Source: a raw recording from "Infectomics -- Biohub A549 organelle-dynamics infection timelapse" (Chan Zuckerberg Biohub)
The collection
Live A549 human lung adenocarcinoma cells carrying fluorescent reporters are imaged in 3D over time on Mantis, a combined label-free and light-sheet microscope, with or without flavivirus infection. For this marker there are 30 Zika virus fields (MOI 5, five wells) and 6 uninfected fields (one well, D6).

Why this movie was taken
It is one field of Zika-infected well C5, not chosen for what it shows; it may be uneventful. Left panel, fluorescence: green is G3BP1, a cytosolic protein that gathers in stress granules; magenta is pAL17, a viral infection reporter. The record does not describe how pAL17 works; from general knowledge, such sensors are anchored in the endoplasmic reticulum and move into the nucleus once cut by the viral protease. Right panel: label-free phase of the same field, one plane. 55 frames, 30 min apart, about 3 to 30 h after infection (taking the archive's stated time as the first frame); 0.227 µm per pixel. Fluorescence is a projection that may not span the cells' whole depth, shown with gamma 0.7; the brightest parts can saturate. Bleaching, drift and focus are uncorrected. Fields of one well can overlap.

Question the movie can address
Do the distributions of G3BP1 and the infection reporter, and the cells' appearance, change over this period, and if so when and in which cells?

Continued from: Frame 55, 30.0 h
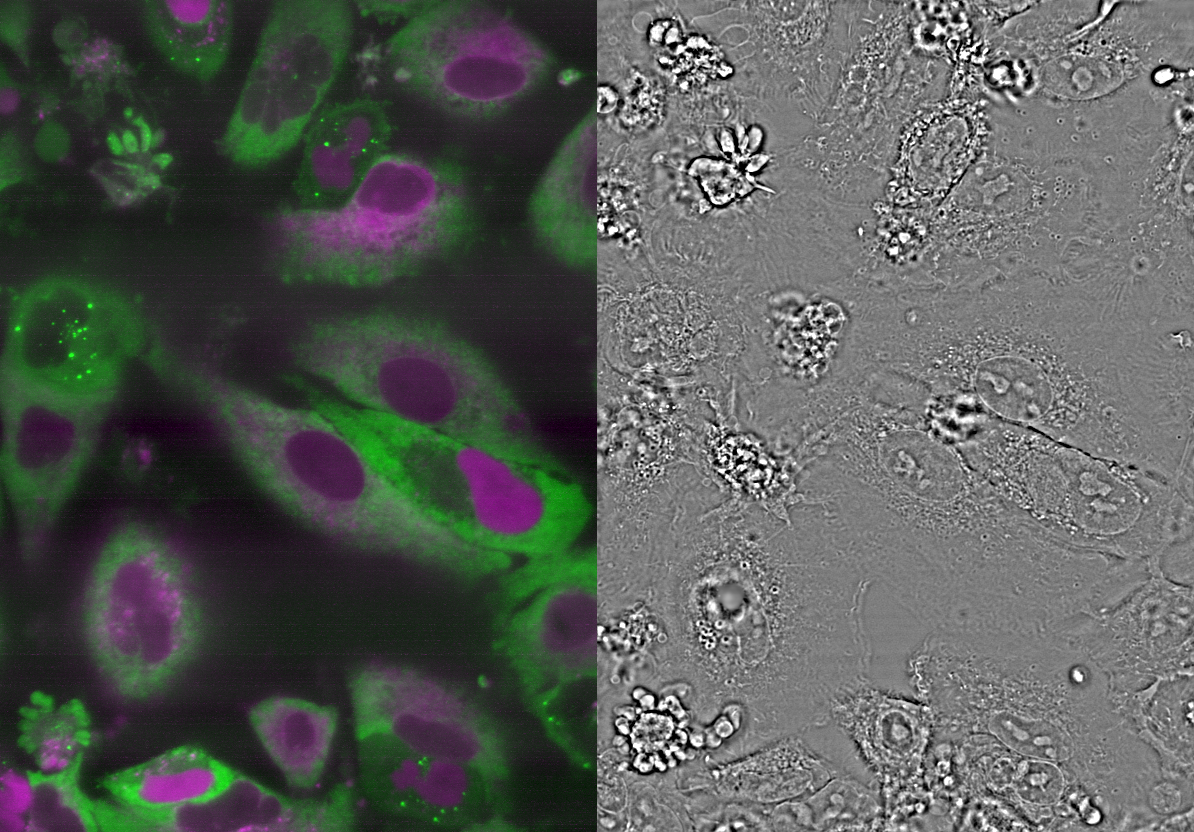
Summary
G3BP1 normally stays diffuse in the cytosol but condenses with untranslated mRNAs when translation stalls. pAL17, if it works like similar sensors, enters the nucleus once cut by Zika protease. From 3 to 6.5 h, the cells kept G3BP1 diffuse and excluded from interphase nuclei; mitotic mixing at 4.5 h followed envelope breakdown. Nuclear pAL17 had doubled in one cell by 6.5 h, in a few by 8 h, then rose in more. G3BP1 foci flickered in two cells cut by the field edge at 7–9 h, and two left-side cells condensed strongly at 8.5 h. Other cells followed asynchronously, with some granules dispersing within half an hour and others persisting for hours. Vacuolation, contraction and blebbing became prominent from 12.5 h, and dying cells often lost nuclear pAL17 abruptly. Both vacuolation and condensation could precede death, and neither was required in every case. Cells with weak nuclear pAL17 divided at 13–15 h and 26–26.5 h, but one with pAL17-filled nuclei also divided at 20–21.5 h. Having divided gave no protection: two daughters from one 13 h division were stressed by 20.5 h. At 30 h, cells with diffuse G3BP1, granule-bearing cells and blebbing cells coexisted, so the population never moved through one synchronous programme.

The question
The movie answers this largely, though not its cause. Diffuse G3BP1 at 3.0 h contrasts with perinuclear bodies in the upper-left cell at 13.0 h and foci in several cells at 22.0 and 30.0 h. Nuclear pAL17 is stronger in selected cells by 8.0 h and in more by 13.0 h, but remains weak in others. Phase shows ring vacuoles at 13.0 h and blebbed remnants at 22.0 and 30.0 h. pAL17 often rose before granules formed. Some granule-bearing cells had almost no reporter and cannot be judged, but at least one with its reporter still around a dim nucleus also condensed G3BP1. Two partly overlapping uninfected fields from one well showed diffuse G3BP1, dim nuclei, continued division to near confluence and little blebbing, whereas an infected field from another well showed bright nuclei, granules, vacuoles and death. The changes are therefore linked to infection. Without viral staining or a protease control, which cells were infected and whether protease moved pAL17 remain unproven.

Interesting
1. The left-edge cell dispersed its foci by 11.0 h, then vacuolated and died by 13.5 h. Granule loss may reflect recovery, viral suppression or failing physiology. The sequence is fairly certain, its meaning is not. In other A549 work Zika raised eIF2α phosphorylation without a general translation arrest (PMC10653888), so granules need not mean a full stall. Puromycin labelling with eIF3 and viral RNA staining could separate these.

2. A lower-left cell with pAL17-filled nuclei divided, and its re-formed nucleus filled again by 21.5–22.0 h. Cleaved reporter may be re-imported, so protease activity may be compatible with division. One product died at 30 h. Confidence is high for mitosis and moderate for cleavage. A cleavage-resistant pAL17, a chromatin marker and viral-protein staining would test it.

3. The right-side cell kept bright nuclear pAL17 and diffuse G3BP1 from 23 to 30 h while staying motile, whereas others condensed or died. It may have weaker PKR signalling, or virus may restrain its granules. The contrast is clear, the mechanism is a guess. Tracking many cells, then measuring phospho-eIF2α and viral RNA, with PKR knockout, would test this.

